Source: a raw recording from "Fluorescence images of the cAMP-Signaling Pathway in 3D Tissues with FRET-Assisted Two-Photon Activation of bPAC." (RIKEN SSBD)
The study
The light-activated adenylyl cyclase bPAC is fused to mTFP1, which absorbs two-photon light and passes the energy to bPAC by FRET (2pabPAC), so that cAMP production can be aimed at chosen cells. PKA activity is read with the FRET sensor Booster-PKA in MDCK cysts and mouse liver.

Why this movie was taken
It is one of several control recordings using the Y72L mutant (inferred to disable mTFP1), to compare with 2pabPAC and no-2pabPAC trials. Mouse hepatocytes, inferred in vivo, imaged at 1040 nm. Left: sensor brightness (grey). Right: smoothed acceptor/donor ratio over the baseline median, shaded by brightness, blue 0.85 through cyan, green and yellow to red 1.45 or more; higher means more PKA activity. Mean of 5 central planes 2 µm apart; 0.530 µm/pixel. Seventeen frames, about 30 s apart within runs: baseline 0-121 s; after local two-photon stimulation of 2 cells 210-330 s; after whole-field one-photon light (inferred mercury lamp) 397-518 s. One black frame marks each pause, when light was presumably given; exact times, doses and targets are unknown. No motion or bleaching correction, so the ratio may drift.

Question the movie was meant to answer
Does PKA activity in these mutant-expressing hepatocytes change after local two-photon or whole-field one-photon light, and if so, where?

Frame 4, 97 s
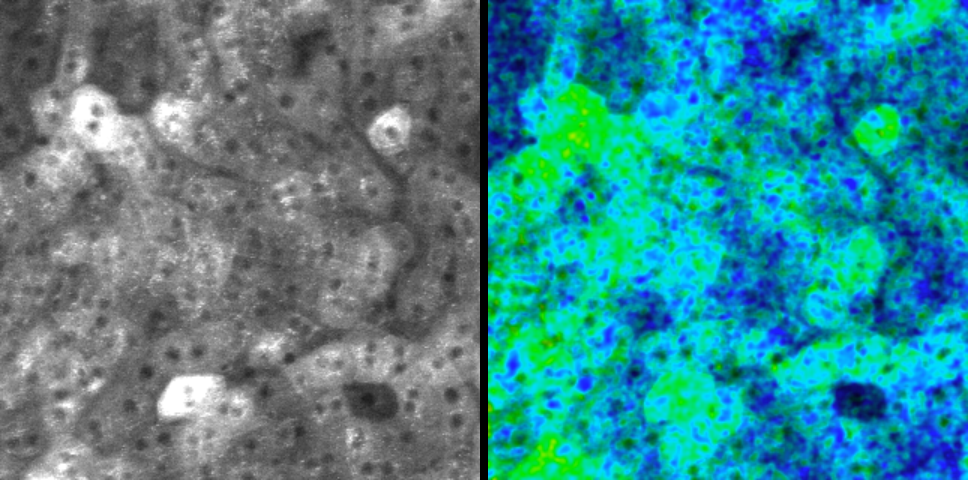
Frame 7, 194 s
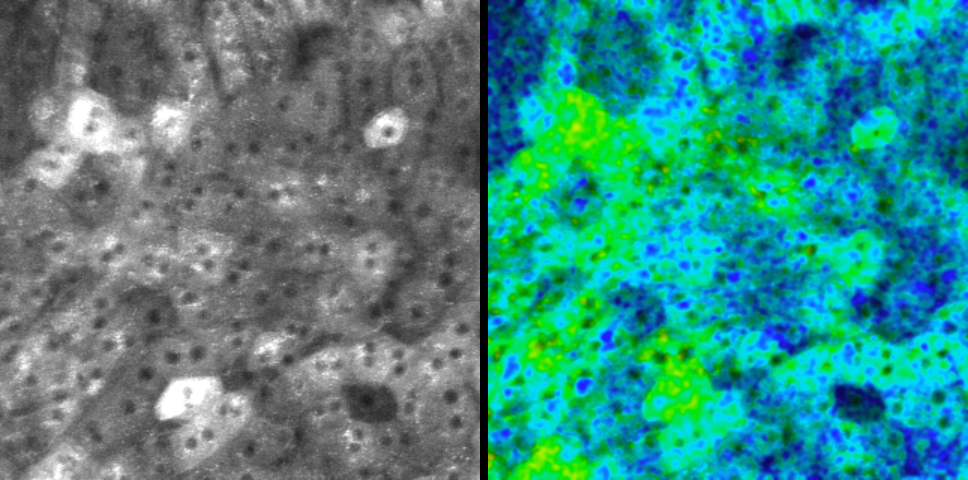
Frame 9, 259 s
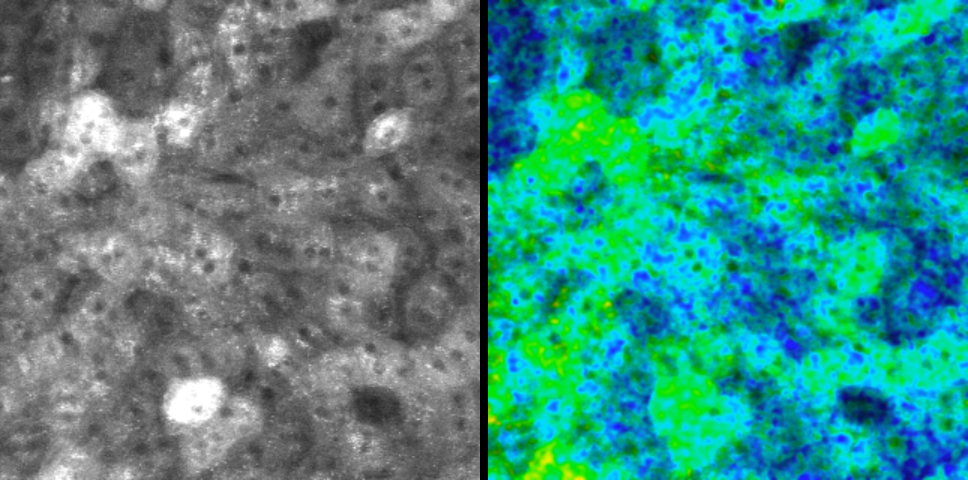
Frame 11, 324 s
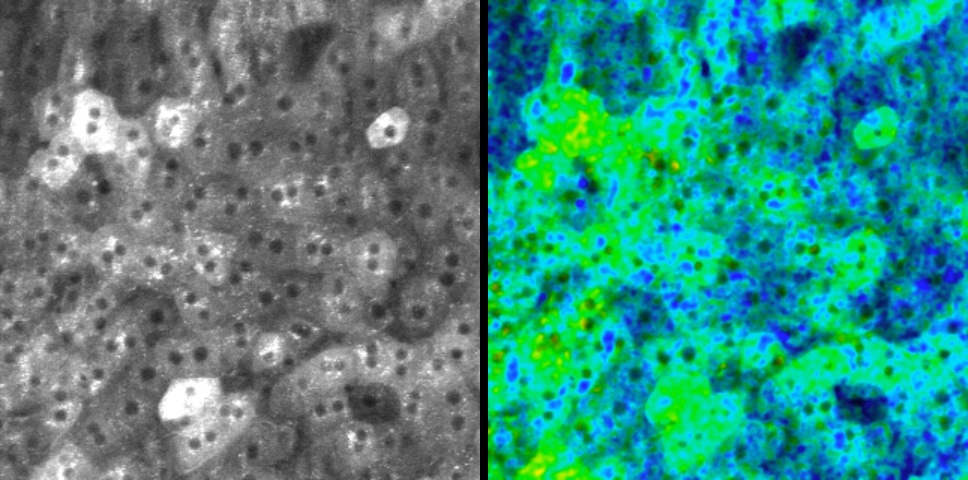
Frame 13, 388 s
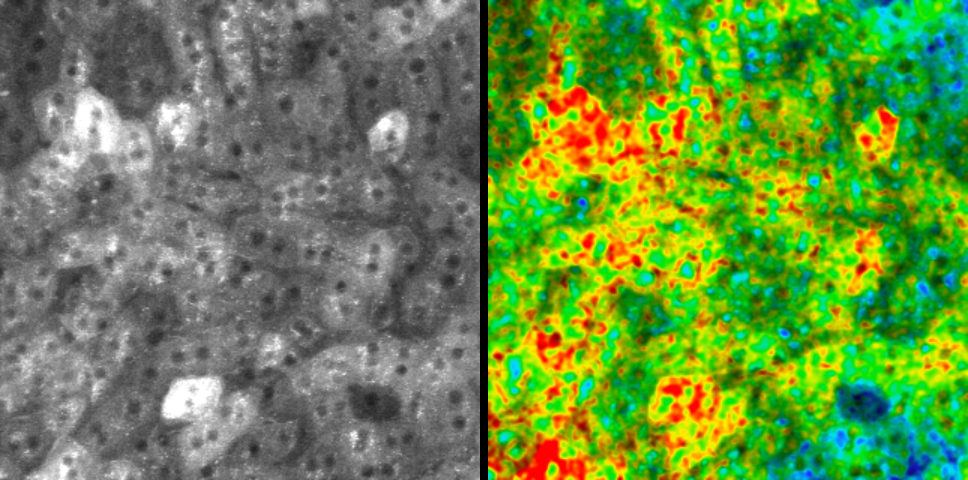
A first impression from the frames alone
Two transient PKA foci after local two-photon light in a mutant expected not to relay it. Seen: in the first view after the local stimulus, two separate patches rise by about 0.10-0.12 (values from my notes), roughly 115 µm apart and about 40 µm across. They lose most of their excess by 259 s and are nearly level with their surroundings at 324 s. No baseline frame shows such patches. Inference: their number matches the two targets, and their reversal argues against bleaching, so a little cAMP was probably made there. Direct two-photon excitation of bPAC's flavin, incompletely disabled mTFP1 or a local heat or damage response could each explain it. The target positions are unknown.

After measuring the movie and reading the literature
Two faint PKA spots in a light-tool control
In one of four mouse-liver recordings of a light-switch mutant meant not to answer focused infrared light, two small cell groups showed a weak rise in a PKA sensor signal that faded within about two minutes; the cause is untested.

Three tests the causal claim needs cannot be run: matching the foci to target coordinates, varying the dose, and stimulating a light-dead bPAC. The one repeat test that could be run came out against generality: of four Y72L movies only this one shows foci.

The observation stands. Y72L is the control expected not to relay focused two-photon light to bPAC. In the first frame after the local stimulus, two hepatocyte patches rise to +0.115 and +0.07 above the field, against at most 0.037 in baseline frames; each covers about 1,500-1,800 um2. Masks drawn on that frame were tested on the next: the excess persists at 0.043 and 0.030, and none of 303 placebo placements in this movie or 2,000 in four other movies reaches it. By frames 10-11 neither focus stands out. The excess falls with time constants of 63 and 47 s, but the tissue does not return to baseline, because the whole field has risen by about 0.03.

Could processing have made them? Registration, a second colour index and the weak brightness-ratio correlation (-0.14) argue against motion, display or simple plane shift. The movie averages five planes and smooths the ratio, which can enlarge a single-cell signal, blur borders and dilute its height. So the multi-cell size, and any spread through gap junctions, are not established. The raw channels were not available.

For scale, the same analysis on one 2pabPAC movie finds one focus of +0.289 and about 10,000 um2. The mutant foci are weaker, smaller and faster-fading. The no-2pabPAC movie shows none, but could have hidden a focus as weak as the upper one. The three silent Y72L movies could not easily have hidden either within the imaged planes, although their actual targets and doses are unknown. They are from 14 July, this one from 17 July.

My reading, an inference for this movie only, is that the stimulus made a little cAMP in cells with working bPAC (about 70%). Lamp light later raised the ratio there by about 0.25, yet no more than around them, so the foci do not mark unusually high expression. Direct flavin excitation is the likeliest single route (about 40%); residual antenna function, a construct mix-up and an endogenous response to heat or damage remain open.

The nearest paper opened, PMC7051981, shows that a sufficiently sensitive calcium actuator responds to direct two-photon light. What is left as new is narrow: one of four antenna-mutant recordings is not silent. The source paper could not be read, so it may already show this.

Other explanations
1) Heat, laser damage or another endogenous response to the focused beam, about 17%. For: local, dose unknown, and decay faster than in the positive control. Against: no brightness or structural change beyond noise in frame 7 and recovery in about 2 min; none in the no-2pabPAC movie, but that is one movie from another day, and it could have hidden a focus like the upper one (an injected 0.053 focus recovered at only 7%, 0.08 at 97%).
2) Spontaneous or hormone-driven PKA activity, about 6%. For: the whole field rises by 0.02-0.036 in the same run, a rise not seen in the other five movies' medians, and a faint third area left of the upper focus appears in frames 9-11. Against: timing, two foci, absence in baseline.
3) Sensor photophysics (dark state, bleaching), about 4%. Against: brightness only 1.5-1.9% lower, within the field's scatter; multi-cell extent.
4) Motion, plane shift, averaging or display artefact, about 3%. Against: registration, placebo placements, brightness-ratio correlation and a second colour index.

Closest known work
Nearest opened: PMC7051981 (passages). Same: an optogenetic actuator, eOS1, is driven directly by two-photon light (940 nm) when sensitive enough, while the weaker OS1 mainly gave phototoxicity at higher power. Different: a calcium tool in T cells, not bPAC, PKA or liver. Left as new: only that 1 of 4 antenna-mutant liver recordings shows two weak PKA foci after local light. PMC12696511 (passages): cites the parent method, Kinjo et al. 2019, which I could not read. PMC9251444 (passages): Booster-PKA design only. PMC13360413 (opened): bPAC with red cAMP sensors; no match for two-photon, mTFP1 or 2pabPAC. PMC3849486 and PMC3887319 (abstracts only): connexin passage of cAMP in cancer cells, connexins in hepatocytes; they make multi-cell spread plausible but do not test it.

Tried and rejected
Rejected as the cause: drift (registration); chance (baseline maxima, placebo masks, held-out frame 8); brightness or plane change; hue decoding (second index).
Results that went against my reading: no repeat in 3 Y72L movies despite good sensitivity; faster decay than the positive control; no extra lamp response at the foci; in the absolute, non-ring comparison the upper focus is no longer above the placebo maximum in frame 9 (0.050 against 0.053) and both are below it in frames 10-11; in the band-pass map the upper focus reaches 0.038, only twice this movie's null maximum and about equal to the noisiest no-2pabPAC baseline frame (0.037); image correlation in the upper focus is 0.88 in frame 7 and falls to 0.74 in frame 9; one silent Y72L movie (20200714_3rd) shows small late patches up to 0.052 in frames 10-11, not just after the stimulus. Injection recovery in the positive control was lower (88% and 47%). Radial profiles show no moving front.
Searches: ten used.
Corrected from the first draft: the lower peak is about 40% of the positive control's, not one third.

